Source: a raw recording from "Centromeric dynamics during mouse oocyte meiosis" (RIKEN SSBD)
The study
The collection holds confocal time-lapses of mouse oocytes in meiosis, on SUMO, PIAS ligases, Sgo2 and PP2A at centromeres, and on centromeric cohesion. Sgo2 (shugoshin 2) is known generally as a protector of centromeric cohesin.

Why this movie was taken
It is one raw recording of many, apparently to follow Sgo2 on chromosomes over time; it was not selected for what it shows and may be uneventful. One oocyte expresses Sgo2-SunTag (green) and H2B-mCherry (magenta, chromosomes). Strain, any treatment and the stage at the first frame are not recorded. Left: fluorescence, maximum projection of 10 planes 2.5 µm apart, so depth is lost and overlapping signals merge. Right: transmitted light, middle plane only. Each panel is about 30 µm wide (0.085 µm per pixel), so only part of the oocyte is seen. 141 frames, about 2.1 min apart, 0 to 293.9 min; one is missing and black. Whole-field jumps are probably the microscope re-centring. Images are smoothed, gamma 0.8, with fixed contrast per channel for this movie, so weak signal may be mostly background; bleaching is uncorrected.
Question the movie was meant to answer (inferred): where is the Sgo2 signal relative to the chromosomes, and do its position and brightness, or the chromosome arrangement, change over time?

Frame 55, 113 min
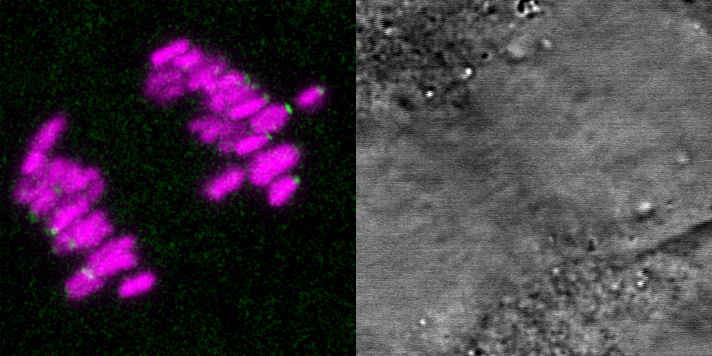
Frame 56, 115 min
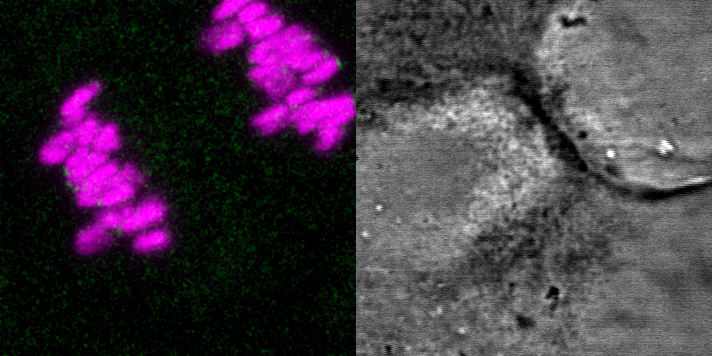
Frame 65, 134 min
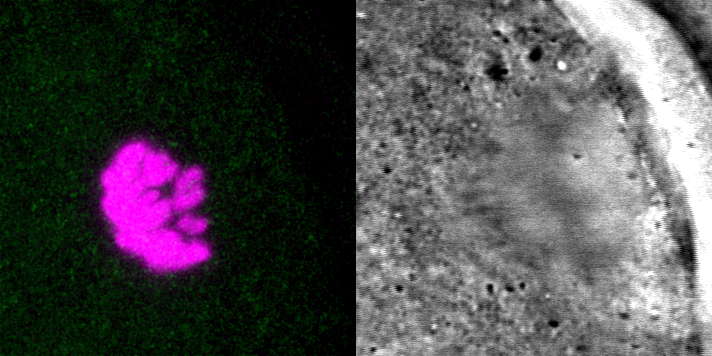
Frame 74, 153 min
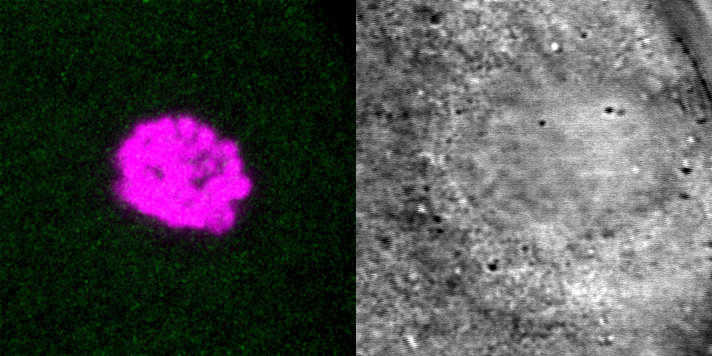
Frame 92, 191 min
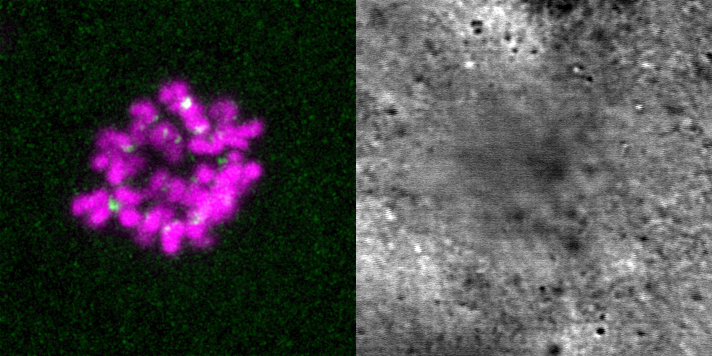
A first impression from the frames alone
Sgo2 leaves centromeres within minutes of homolog separation, is absent for about 50 min, then reloads on chromosomes that never visibly decondense. Seen: Sgo2 foci dim on both homolog sets at 113-118 min while the H2B rods stay sharp. None stands out from about 122 to 172 min. Foci return from 178 min and are bright by about 200 min. Knowledge: SGO2 protects centromeric cohesin, and mouse spermatocytes also lose and reload it between divisions (PMC2652116). Inference: sisters pass through a window with little detectable protector, so cohesin may be safe then only because separase is off, or because an undetected Sgo2 pool remains. The sharp loss also suggests a cell-cycle-linked switch, such as reduced kinase activity or proteolysis. The basic cycle is not new, and the two sister recordings named in the summary show it too.

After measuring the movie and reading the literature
Cohesion protector Sgo2 vanishes and returns between divisions
In four of four filmed mouse egg cells, the tagged protein that guards the glue between sister chromatids fell below detection after the first division for about an hour or more and then came back, a cycle that published work already describes.

What could not be tested comes first. All four oocytes carry the same Sgo2-SunTag construct, with no other tagged centromere protein and no endogenous staining, so label specificity rests on published work. Cohesin, separase and kinase activity are not visible.

Sgo2 protects the cohesin that must hold sister chromatids together after homologs part. In metaphase I the main oocyte has about 33 green foci per frame, where background would give about 3. Foci are still bright as homologs begin to separate at 109 min, halve in about 5 min and reach background at about 122 min, on both sets. The rods are still distinct then. All 29 frames from 120 to 178.5 min stay below 1.3 times background. Foci then return over 15-20 min as the clump opens into prometaphase II, and end brighter, so bleaching cannot explain the gap.

The gap and return occur in 4 of 4 oocytes. Whole loss from metaphase I was filmed in 2 of 4 (main, L12), on both sets each time. In L12 the gap was followed on what appears to be the polar-body set, so return on the oocyte side is filmed in 3 of 4.

Evidence against full absence: pasted foci at 20% of metaphase brightness are barely separable and at 30% mostly are; a few gap frames hold more spots than expected, such as 12 against 5.4; and isolated frames in the other gaps pass the threshold. 'Below about 20-30%' is the supportable wording.

Could processing make this? Projection, sparse planes, smoothing and the display floor can hide weak foci, but H2B edges stay sharp, and bright foci would have been seen in every gap. They cannot produce the large fall and return.

The best explanation is normal displacement of Sgo2 at meiosis I exit and re-recruitment at meiosis II entry. A fall in Cdk1, Bub1 or Mps1 activity is a plausible, untested cause; release and proteolysis are not separated. The reader's question about how cohesion survives is sound but omits the SUMO/PIAS pathway.

The cycle is known. The nearest opened paper states that most endogenous Sgo2 is displaced at meiosis I exit before re-recruitment (PMC12436617). Another filmed an Sgol2 fusion through this interval (PMC8013787), and spermatocytes do the same (PMC2652116). One reports endogenous SGOL2 near kinetochores to telophase I (PMC8629431). The presumed source, Ding et al. 2018, was not read; I recall that it starts from undetectable shugoshin at this stage. At most the minute-scale timing is new.

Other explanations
1. Partial loss with a pool below 20-30% remaining: not excluded, compatible with the main explanation; about 50%.
2. SunTag/scFv artefact (probe lost, Sgo2 stays). For: one construct, no control. Against: endogenous displacement is stated in PMC12436617 and seen in spermatocytes in PMC2652116; a different fusion was filmed in PMC8013787 Fig EV5A, figure not viewed. About 5%.
3. Focus, depth or crowding in a projection of planes 2.5 µm apart. Against: foci are lost while rods are still separate and H2B edges stay as sharp. About 2%.
4. Bleaching. Against: foci return brighter (107 against 75). Below 1%.
5. Proteolysis and resynthesis instead of release and rebinding: not distinguishable here.

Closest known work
Nearest opened: PMC12436617 (opened in part): mouse oocytes; most endogenous Sgo2 displaced at meiosis I exit, then re-recruited at high levels (citing Gryaznova 2021, Mengoli 2021). Same finding. Left as new: at most minute-scale timing, which the passages read do not give.
PMC8013787 (opened in part): mNeonGreen-Sgol2 filmed every 5 min from GVBD to metaphase II (Fig EV5A). Same kind of movie, different tag; figure not viewed.
PMC2652116 (opened in part): mouse spermatocytes; SGOL2 disappears in the telophase I/early interkinesis transition and reloads in interkinesis. Same cycle; male, fixed cells, true interkinesis nucleus.
PMC8629431 (opened in part): endogenous SGOL2 near kinetochores from metaphase I to telophase I; differs by reporting presence in telophase I.
PMC5612927 (abstract only): Bub1 and Mps1 activity needed for Sgo2 localisation.
Ding et al. 2018 (not opened): presumed source.

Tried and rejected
Bleaching, duplicated frames and missing frames (28 in main; 23, 42, 52, 55, 82, 88, 93 in L17) as causes; defocus, by H2B edge sharpness. Clipping at the display floor: 14% of chromosome-area green pixels are zero in main's gap, 2% in L24, 19% in L12, 36% in L17, so some faint signal can be cut, but pasted foci at 30% are still raised in all four movies; this test adds signal after clipping, so it does not fully measure clipped loss. Treating 'not visible' as zero was rejected. Green on chromatin against a ring in the gap was 9.2 against 10.7: no diffuse enrichment. No control movie that keeps its signal was offered. Gomez et al. 2007 (PMC1796771) is not in the open collection.

